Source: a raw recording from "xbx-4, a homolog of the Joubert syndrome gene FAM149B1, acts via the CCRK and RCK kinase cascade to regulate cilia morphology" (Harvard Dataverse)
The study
The authors study XBX-4, the worm homolog of the Joubert syndrome protein FAM149B1, in sensory cilia. They filmed GFP-tagged XBX-4 in amphid, phasmid and AWA cilia of wild-type and dyf-18 mutant worms, to make kymographs and measure particle velocities. All deposited recordings are included, also those filed as not moving or discarded, so movement should not be assumed.

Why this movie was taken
It is one of the dyf-18(ok200) AWA recordings; DYF-18 is the worm CCRK kinase. It shows a live head at the cilia of the AWA olfactory neuron. Grey is XBX-4::GFP, expressed from a gpa-4-derived AWA promoter (promoter and tag order inferred from the file name). Dendrites and autofluorescence may also appear. Single plane, one channel (488 nm), 362 frames 0.301 s apart, 0 to 108.6 s; 512 x 512 px, 0.133 µm per pixel (about 68 µm across). No stimulus is recorded; age, immobilisation and orientation are unknown. Light smoothing, fixed contrast, gamma 0.62, no bleach correction; bright spots may clip. The stack was probably motion-aligned, so moving black edges and whole-image jumps or rotations can be artefacts.

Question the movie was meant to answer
Where is XBX-4::GFP in AWA cilia without normal DYF-18, and does any of it move along them?

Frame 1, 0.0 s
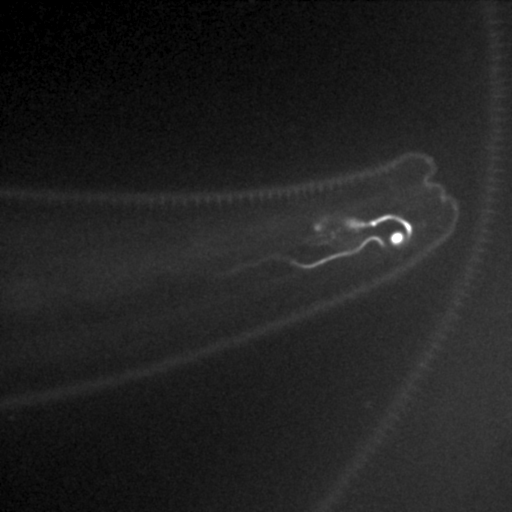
AWA is a pair of olfactory neurons that detect attractive odours such as diacetyl. Each sends a dendrite forward to the nose, where its cilium normally branches within the pocket of the amphid sheath glia. Kinesin-2 motors carry intraflagellar transport (IFT) trains outward and dynein returns them. In other work, DYF-18 acts upstream of the MAK-family kinase DYF-5 to restrain cilium length and shape AWA's cilium, and losing DYF-18 lengthens cilia in other worm neurons (PMC9391949). The movie asks where XBX-4 settles when this kinase pathway is disrupted, and whether IFT or another process moves it.

XBX-4::GFP is already concentrated unevenly in the neuron's distal endings. A bright, hooked process about 7 µm long leaves a small spot, with diffuse patches behind it, and arches around an intense, roughly 2 µm accumulation near the nose. A thinner process, traceable for over 20 µm, starts close to that accumulation and runs toward the rear. It could be an AWA dendrite, or the far part of an overlong, unbranched cilium that turns at the nose and runs backward, as seen in other dyf-18 recordings of this set. The second reading would make the accumulation a turn seen end-on or a swelling, and the spot a ciliary base; a single plane cannot decide, and the accumulation is clipped. Abundant XBX-4 therefore reaches the endings in this mutant, but one frame cannot show whether it moves. The faint ridged outlines are cuticle, including a neighbouring worm's.

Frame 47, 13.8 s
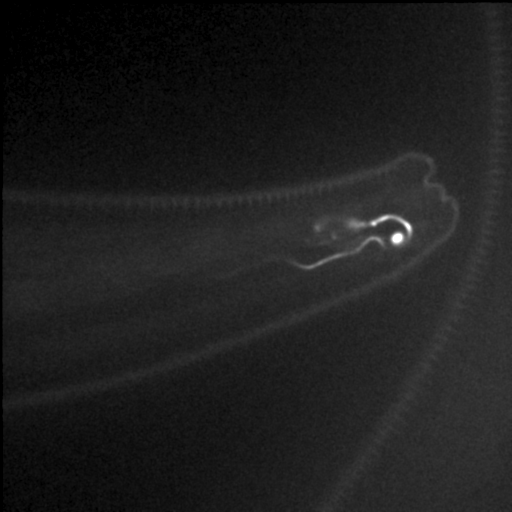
XBX-4 is being carried along the AWA endings in a directed stream, on top of a large resident pool. Faint XBX-4 trains leave the small spot and travel forward along the hook at about 0.7 µm/s. Others run along the thin process from the nose toward the rear at about 1.7 µm/s; one crosses over 10 µm of it in the first 6 s. Traffic in the reverse direction does not stand out in either process.

The forward stream fits anterograde IFT driven by kinesin-2, with the spot as a ciliary base. In other worm cilia, trains move at about 0.75 µm/s while kinesin-II and OSM-3 work together and at about 1.3 µm/s where OSM-3 works alone (PMC3112216). The hook and thin process may therefore be successive parts of one cilium that turns back at the nose, although the thin process is faster than that norm. If it is instead a dendrite, the same stream would be dynein-driven transport out of the ending. The join is not visible, so this remains an inference.

The accumulation, hook and spot keep their places, so the trains carry a small share of the XBX-4. The thin process's rear stretch fades while its front stays distinct, and the diffuse patches dim by under a fifth; nearby cuticle ridges blur too, so this is probably a change of focus.

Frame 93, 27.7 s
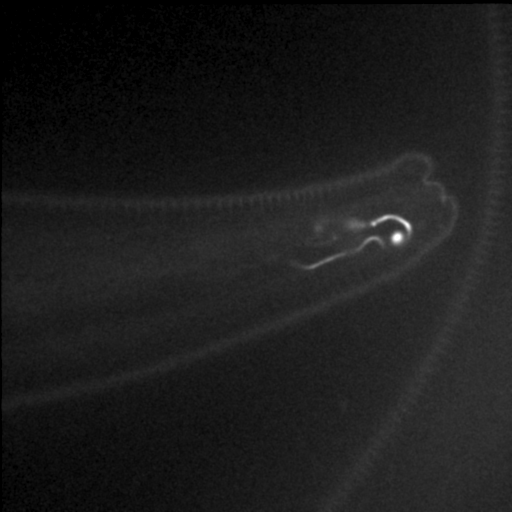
XBX-4 keeps streaming outward through the AWA endings while most of the resident signal fades with focus. Trains still leave the spot along the hook at about 0.7 µm/s and run rearward along the thin process at about 1.7 µm/s, with no clear traffic in the opposite direction. The layout does not change as they pass, which fits a steady flow through a large pool rather than net filling or emptying.

The round accumulation loses roughly a quarter of its signal, the patches about a third and the thin process about a sixth, but the hook does not dim. Bleaching alone should have lowered the hook as well, and no compartment gains what another loses. A small depth shift that keeps the hook in focus explains this better, with some bleaching underneath.

The small spot where the hook begins stays fixed while trains move away from it, so it is an anchored structure and not itself a train. With a moving stream ahead and diffuse patches behind, it is probably a ciliary base, making the hook a cilium and the patches its dendritic ending; without a base marker this is an inference.

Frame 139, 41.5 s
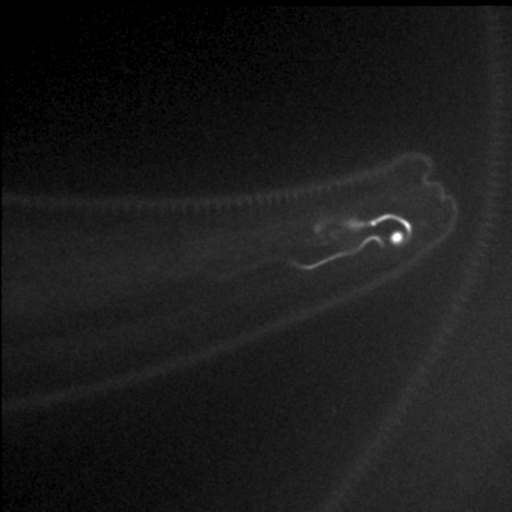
The head shifts slightly in depth between about 33 and 37 s, bringing much of AWA's XBX-4 signal back. The round accumulation recovers by about a quarter and the patches by over a third, while the hook changes little. The faint rear stretch of the thin process reappears along several micrometres at nearly the same time. Such simultaneous recovery shows that part of the fading beforehand was loss of focus rather than loss of XBX-4 or bleaching.

Transport continues under these changes. Trains leave the spot and pass along the hook at 0.6 to 0.7 µm/s, one of them clear from about 30 to 35 s, and others run rearward along the thin process at about 1.7 µm/s. The flow therefore keeps its direction and pace without normal DYF-18.

The endings hold their layout: the hook, its rear spot and the accumulation stay put, and neither process visibly lengthens or retracts. The unusual shape thus looks like an established state that is continuously supplied by moving XBX-4.

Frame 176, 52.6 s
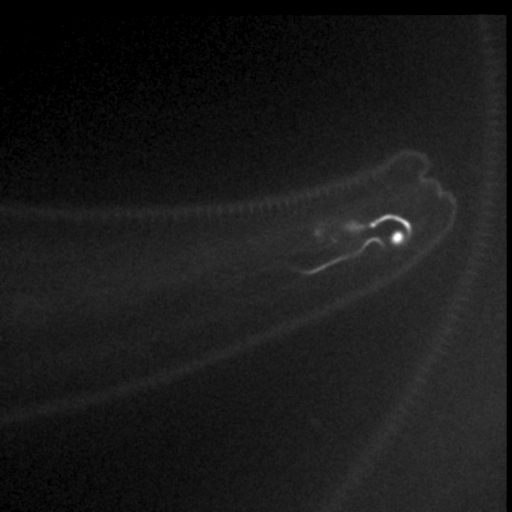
The worm's head makes a small swing late in this interval, and the AWA processes move passively with the tissue. From just after 50 s the body behind the nose shifts by roughly 1.2 to 1.4 µm relative to the endings, and the bend of the thin process is carried the same way by about 0.7 µm. The realigned frame edge moves by a similar amount, so the nose probably bent against a body held in place, most likely by a weak muscle contraction in an incompletely immobilised animal.

The rear stretch of the thin process has faded again, starting before the swing, which fits drifting focus better than XBX-4 leaving and coming back.

XBX-4 trains still run rearward along the thin process, at roughly 1.3 to 1.9 µm/s. In the hook the forward trains cannot be separated from flicker in this short stretch, so a pause there is neither shown nor excluded. The hook, its rear spot and the round accumulation keep their layout, and the patches behind dim only modestly.

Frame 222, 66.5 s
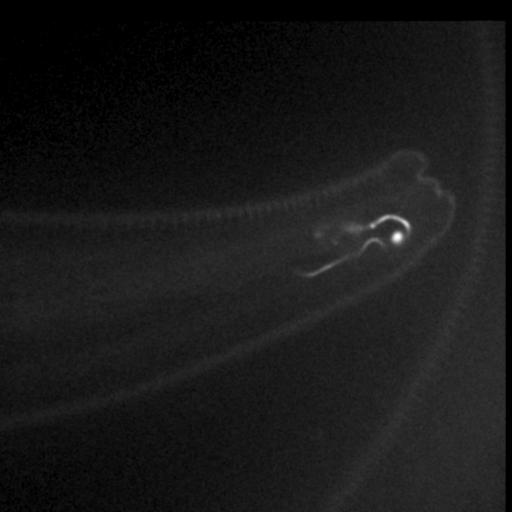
The front of the head makes one more small adjustment and then rests, while XBX-4 in the AWA endings keeps its layout. By about 55 s the body behind the nose has shifted by just under 1 µm relative to the endings, and the bend of the thin process follows by about a third of that. The realigned frame edge moves by about as much as the body, so it is probably the nose that moved, bending slightly against a body held in place, and the thin process yielded with it.

The hook, its rear spot and the round accumulation keep their shapes, which suggests that XBX-4 sits in structures that withstand this bending. The hook dims by about a tenth and the patches by somewhat more, from bleaching, focus or both. The rear stretch of the thin process remains out of view.

Moving XBX-4 is harder to see here but has not stopped. Faint trains still pass forward along the hook, and one distinct train starts rearward along the thin process at about 65 s. Bending of the head therefore does not visibly interrupt the stream. The hook's unchanged length over 66 s says little about DYF-18's role in length control, because cilia usually remodel much more slowly.

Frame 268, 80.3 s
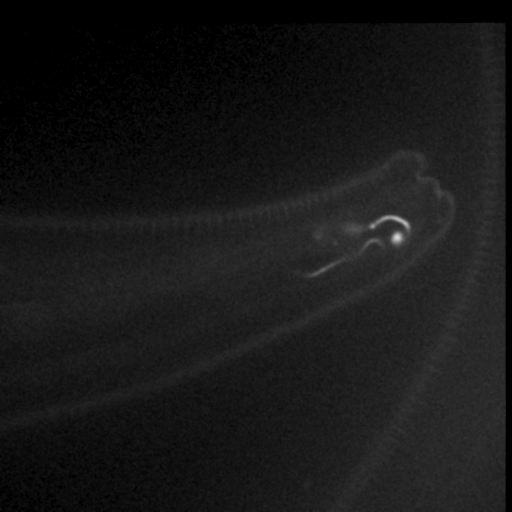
XBX-4 trains again stand out in the hook, moving forward from the spot at about 0.7 µm/s, although the endings as a whole are dimming. Others run rearward along the thin process at about 1.7 to 2 µm/s, including one that crosses its middle between about 65 and 68 s. The stream therefore keeps its direction after the head movement.

The round accumulation loses roughly a quarter of its signal, the front of the thin process and the patches about a third, and the hook about a fifth. Its core was clipped until about 70 s, so earlier fading there would have been hidden. The background glow of the body tissue falls much less, and the two cuticle outlines of the body lie slightly closer together farther back, as they would if the optical section had moved away from the body's mid-plane. A slow depth shift, with some bleaching, explains this better than net export of XBX-4, because no compartment gains and the layout holds.

The hook, its rear spot and the bend of the thin process stay in place, and the nose is quiet.

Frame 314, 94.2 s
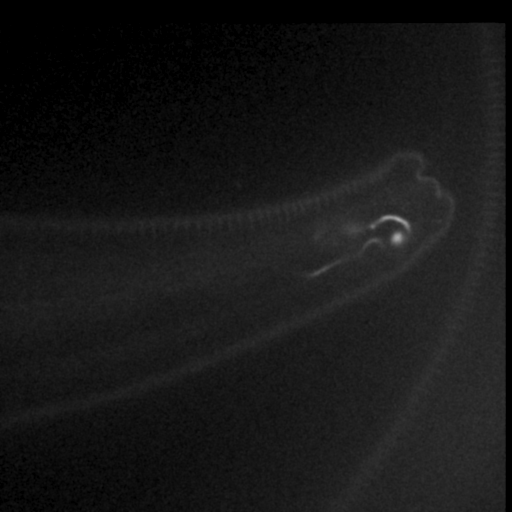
XBX-4 keeps moving through AWA endings that are slowly leaving focus. One clear train travels forward along the hook at about 0.7 µm/s from roughly 82 to 87 s, and others run rearward along the thin process at about 1.6 µm/s.

The accumulation, the hook, the thin process and the patches all lose about a quarter of their signal, while the background glow of the body tissue hardly falls. The patches soften, and the last bit of the thin process behind its straight stretch fades out. The body's two cuticle outlines also draw closer by up to several tenths of a micrometre each while the nose stays still. This supports the idea that the optical section is moving off the body's mid-plane, with bleaching as a smaller contributor.

The spot at the hook's rear has now stayed anchored for 94 s while trains depart from it, as a ciliary base would. Return traffic is not resolved, so XBX-4 may come back in smaller or fainter trains, by diffusion, or not at this rate.

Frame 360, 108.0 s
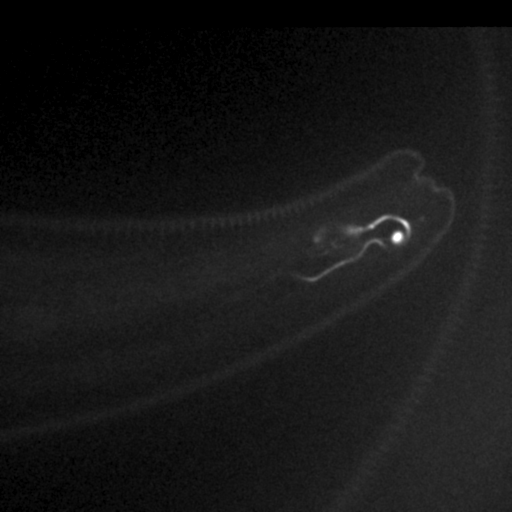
The head shifts back in depth, bringing the AWA endings into focus and showing that most of their XBX-4 had not been lost. Signal weakens further until about 104 s, then from about 105 s the round accumulation, hook, patches and thin process all brighten and sharpen together. The body's cuticle outlines spread by roughly 2 µm farther back, as expected if the section returned nearer the mid-plane. The bend of the thin process is carried by nearly half a micrometre, so the head also moves sideways a little. Such simultaneous recovery does not fit XBX-4 delivery. The hook regains about three quarters and the front of the thin process about half of the signal they had at the start, so bleaching or remaining defocus contributes too.

The thin process is again a continuous line whose front curves down close to the accumulation. This fits a cilium turning back through that point, or a process ending in a swelling. The patches behind the hook resolve into small clumps, possibly XBX-4-rich dendritic membrane or vesicles.

Moving XBX-4 is hard to read while defocused: the front of the thin process still carries rearward signal at roughly 2 µm/s, but no train can be separated in the hook. The hook and its rear spot persist to the end.

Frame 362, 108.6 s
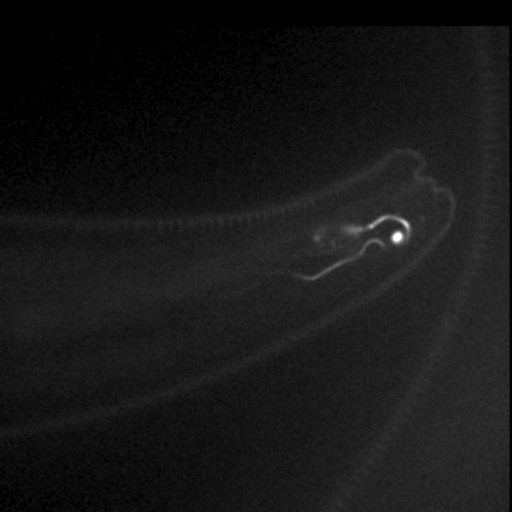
The AWA endings show no visible biological change in these last 0.6 s. The hook, its rear spot, the clumps behind it, the round accumulation and the thin process keep their XBX-4 in place and stay in focus. The bend of the thin process hardly shifts, no more than the realigned frame edge does. Because the recovered signal persists, this weakly supports focus drift, rather than loss of XBX-4, as the cause of much of the earlier dimming.

At the speeds measured earlier, a train would cover only about 0.4 µm of the hook or 1 µm of the thin process here, so this interval cannot test transport. Over the whole recording, XBX-4 reaches AWA's distal endings without normal DYF-18, sits there in stable pools, and is also carried along both processes in one prevailing direction. The stream away from the spot makes the hook probably a cilium, but without a base marker this is still an inference.

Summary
AWA neurons detect attractive odours with cilia at the nose. IFT normally carries cargo along cilia, and in other work DYF-18 acts upstream of DYF-5 to restrain cilium length (PMC9391949). In this dyf-18 mutant, XBX-4::GFP occupies the distal endings from 0.0 s: a 7 µm hooked process with a spot and diffuse patches behind it, an intense 2 µm accumulation, and a thin process running rearward for over 20 µm. This layout persists to 108.6 s, so most XBX-4 is in stable pools. On top of them, faint trains leave the fixed spot along the hook at about 0.7 µm/s, and others run along the thin process from nose to rear at about 1.7 µm/s, most clearly in the first 40 s. The head moves at about 50 to 55 s, and the endings yield passively. Signal dims in phases, with joint recoveries at about 33 to 37 s and just after 105 s, so focus drift explains much of the dimming and bleaching contributes.

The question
The movie answers both parts, with limits. Location: without normal DYF-18, XBX-4 still reaches AWA's distal region, filling the hook, its rear spot, the patches, the accumulation and the thin process. Which of these are ciliary is inferred, because no base or membrane marker is present.

Movement: some XBX-4 does move along them. The trains have one prevailing direction in each process, outward from the spot in the hook and rearward in the thin process. In the hook this fits anterograde IFT, for which about 0.75 µm/s, rising to about 1.3 µm/s where OSM-3 works alone, is known from other worm cilia (PMC3112216). Return traffic is not resolved. Trains are hard to separate in the hook during the head swing and the late defocus. DYF-18 is therefore not essential for XBX-4 transport here, but this recording alone cannot show whether its loss changes speed or frequency.

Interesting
1. The hook and the thin process may be one cilium rather than a cilium and a dendrite. Trains speed up from about 0.6 µm/s near the spot to over 1 µm/s farther along the hook, then about 1.7 µm/s beyond the accumulation, and other dyf-18 recordings in this set show an unbranched process that turns at the nose and carries XBX-4 backward. I am moderately confident; the join is not visible, and dynein-driven transport in a dendrite is the main alternative. Z-stacks with an AWA membrane marker and a base marker would test this.

2. The speed change suggests a hand-over between motors, with OSM-3 alone probably driving the faster part. The speeds are measured, but the motors are a guess, and 1.7 µm/s is faster than usual. Imaging XBX-4 with kinesin-II and OSM-3 markers, or in mutants of either motor, would test it.

3. A large resident pool coexists with the stream, and a spot stays fixed where the stream begins, with small clumps behind. The pool could be bound to axoneme or membrane, or diffusing, and the spot is probably a ciliary base. I am confident that the layout is stable, but turnover is unknown. FRAP of the hook and accumulation would measure exchange, and transition-zone markers would identify the spot.

